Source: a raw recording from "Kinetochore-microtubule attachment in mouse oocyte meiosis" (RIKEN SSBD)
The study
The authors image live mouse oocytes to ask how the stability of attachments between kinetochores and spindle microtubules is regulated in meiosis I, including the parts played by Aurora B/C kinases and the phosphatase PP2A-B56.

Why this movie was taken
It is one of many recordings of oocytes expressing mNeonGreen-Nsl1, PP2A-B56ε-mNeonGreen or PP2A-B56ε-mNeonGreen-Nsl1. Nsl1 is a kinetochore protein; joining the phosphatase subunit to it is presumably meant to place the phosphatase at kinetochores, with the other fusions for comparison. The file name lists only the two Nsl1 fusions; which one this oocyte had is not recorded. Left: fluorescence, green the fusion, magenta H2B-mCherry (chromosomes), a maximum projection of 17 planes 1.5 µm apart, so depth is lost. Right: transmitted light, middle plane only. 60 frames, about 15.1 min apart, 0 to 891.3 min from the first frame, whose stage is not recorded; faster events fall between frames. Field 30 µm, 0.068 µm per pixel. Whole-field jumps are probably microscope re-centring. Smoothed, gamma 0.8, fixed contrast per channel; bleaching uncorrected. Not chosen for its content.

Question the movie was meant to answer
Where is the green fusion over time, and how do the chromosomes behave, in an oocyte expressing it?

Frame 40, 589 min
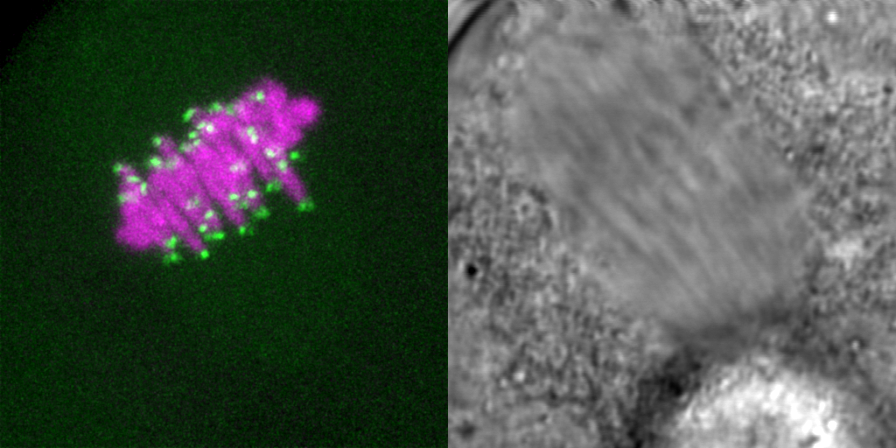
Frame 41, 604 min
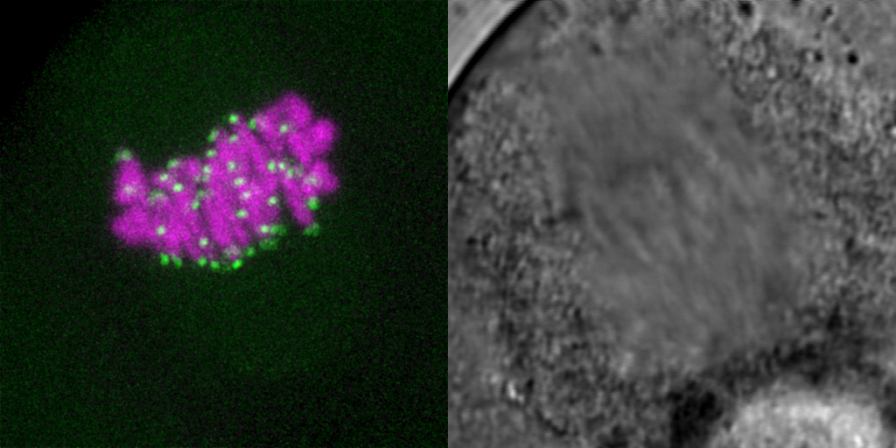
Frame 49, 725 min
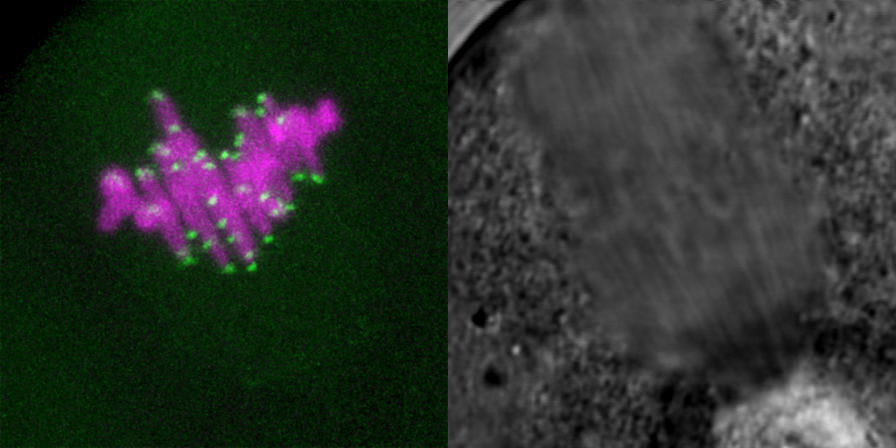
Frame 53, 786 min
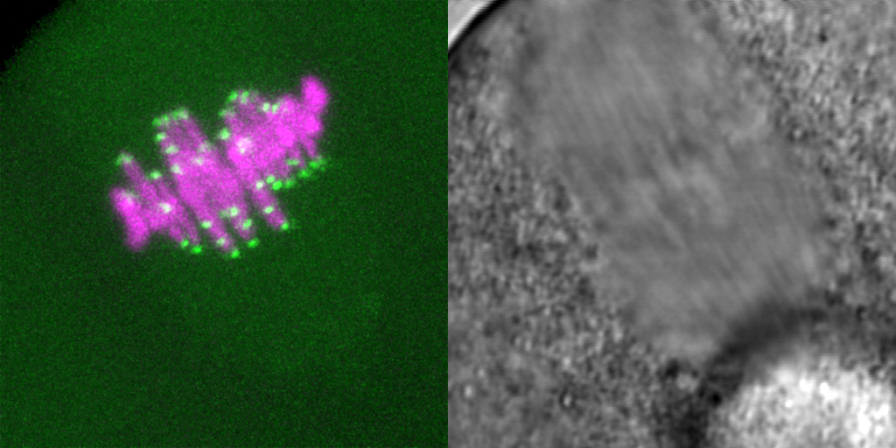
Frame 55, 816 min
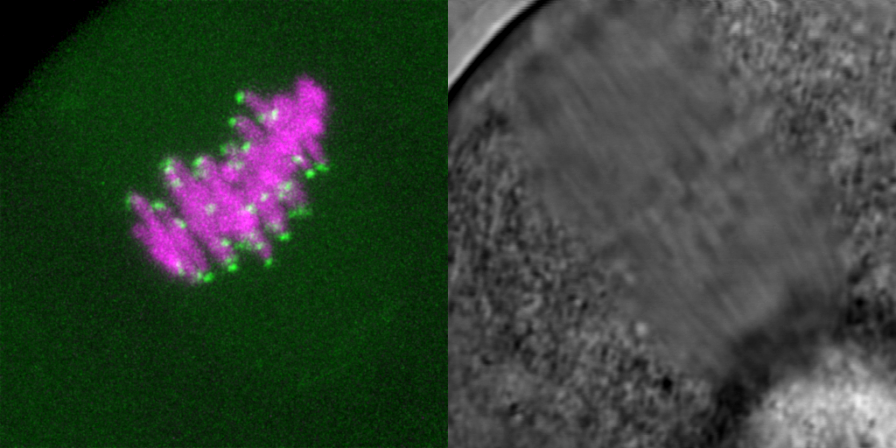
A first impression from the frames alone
Metaphase I persists about 14 h after envelope breakdown, although the spindle is near the cortex and the plate is well formed. Seen: the envelope is lost between 45 and 60 min, most bivalents are stretched by about 287 min, two opposing kinetochore rows form by 574 min, and one pole lies close to the cell edge from about 589 min. No homologue separation, midzone, cortical bulge or polar body is visible up to 891 min. Established knowledge: mouse meiosis I often ends 7-10 h after breakdown, and earlier notes report other oocytes of this set dividing at 4.5-7 h. Inference: spindle positioning and the anaphase trigger have come apart in this oocyte. Kinetochore PP2A-B56 would be expected to favour stable attachments and checkpoint silencing, so a restless plate without anaphase does not look like simple over-stabilisation. It fits persistent checkpoint signalling, a dominant effect of the Nsl1 fusion, or imaging or injection stress. The fusion's identity is unrecorded, so none of these is favoured.

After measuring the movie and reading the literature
One oocyte stays undivided in metaphase I
One mouse egg cell of four examined lined up its chromosomes and moved its spindle to the cell edge, yet had not divided almost 14 hours after its nucleus broke down, while the other three had divided within about 4.3 to 7.2 hours.

One of four oocytes did not divide. It loses its nuclear envelope between 45 and 60 min, stretches its bivalents, narrows its plate late, at about 514-589 min, and has its spindle beside the cell edge from about 574-589 min. Up to 891 min, at least 13.8 h after breakdown, there is one plate and no separation, midzone, bulge or polar body. Why, and whether it divided later, is untested: no checkpoint, cyclin or securin signal was recorded, and the construct is unknown.

Two measurements check for a missed division. The chromosome mass keeps a long axis of 15.3-16.7 µm from frame 36, where the three other oocytes jump to 43.6, 33.3 and 23.2 µm at anaphase. The H2B total never halves in frames 30-60, but falls by about half or more in 3 of 3 others as one chromosome set leaves the field. Depth projection cannot produce this: it could hide separation along the optical axis in one frame, not through rotation over 5 h with two facing kinetochore rows. Projection could, however, produce part of the plate motion (axis 129° to 167° to 126°; a kinetochore reaching 7.9 µm and returning), so that is weak evidence for unstable attachment. Cortical proximity is by eye from one transmitted plane; the automatic distance failed in most frames. The movie stops at 891 min, so long delay and arrest cannot be told apart.

The others divide at about 4.5, 5.8 and 7.1 h. One was imaged three times as often, which speaks against the imaging regime as a general cause. The other oocyte with bright kinetochore green divided earliest, from a poorly aligned state, which speaks against a bright kinetochore fusion being enough.

That positioning and anaphase 'have come apart' is a fair description, but not a surprise: the spindle normally moves before anaphase, and individual oocytes arrested at metaphase beside dividing ones are described in PMC6168559, the nearest paper opened. A good plate does not prove a silent checkpoint either (PMC5665484). Nothing is left as new beyond one more case.

The best reading is an ordinary, sporadic failure or long delay of metaphase I exit; failure of the APC/C step is inferred. The source text and Figure S5E could not be read. Decoding constructs and timing every oocyte in the set would be the useful next step.

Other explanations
(1) Persistent checkpoint signal despite a good plate. For: rocking plate and excursions; DNA damage gives checkpoint arrest with k-fibres and bivalent stretch intact (PMC5665484). Against: no Mad1/Mad2 recorded; plate motion may be partly projection or spindle rotation. Untested. 
(2) Dominant effect of the fusion or its dose. For: bright kinetochore fusion here. Against: other2 is also bright at kinetochores and divides earliest, about 4.5 h. Construct and dose unknown. Untested. 
(3) Imaging regime. Against: 3 of 3 others divided, one imaged three times as often. Individual injection or light damage remains possible. 
(4) Merely slow. Not excluded; already about twice the slowest of the three others. 
(5) Drug arrest. No drug named in record or file name; Methods not readable. 
(6) Division missed between frames or out of view. Rejected: H2B total does not halve and one plate remains in every frame. 
(7) One wrongly attached bivalent at the plate end. A round lump without visible green on its outer side persists at upper right; cannot be told from an outward-looping bivalent in projection.

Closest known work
Nearest: PMC6168559 (opened, passages): spindle moves to the cortex before anaphase, and some oocytes imaged under identical conditions remain arrested at metaphase. Same: arrest of individual oocytes beside dividing ones. Differs: no kinetochore fusion, no plate dynamics. What is left as new: only that one oocyte of this set did it, which is not a new result. 
PMC5665484 (opened, passages): metaphase I checkpoint arrest with k-fibres and bivalent stretch intact; caused by etoposide. 
PMC2082075 (opened, passages): control oocytes extrude polar bodies 7.5-9.5 h after breakdown in that strain; movies used only if at least 80% extruded, so some failure was tolerated. 
PMC3220673 (opened, passages): one bivalent supports checkpoint activity for several hours; oocyte halves. 
PMC3898714 (opened, passages): univalents give indefinite arrest, rare misaligned bivalents do not; mutants. 
PMC7363986 (opened, passages): summarises the probable source paper; no arrest case.

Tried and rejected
Valley score as an anaphase detector: high in prometaphase and misses other4's anaphase; replaced by H2B long axis and H2B total. Automatic plate-to-edge distance: fails in most frames, so cortical proximity is by eye. Kinetochore row separation: noisy in projection. Fusion intensity across movies: not comparable, contrast set per movie. Late rise in green: co-varies with H2B and background. Green-free lump at the plate end as an unattached bivalent: ambiguous.

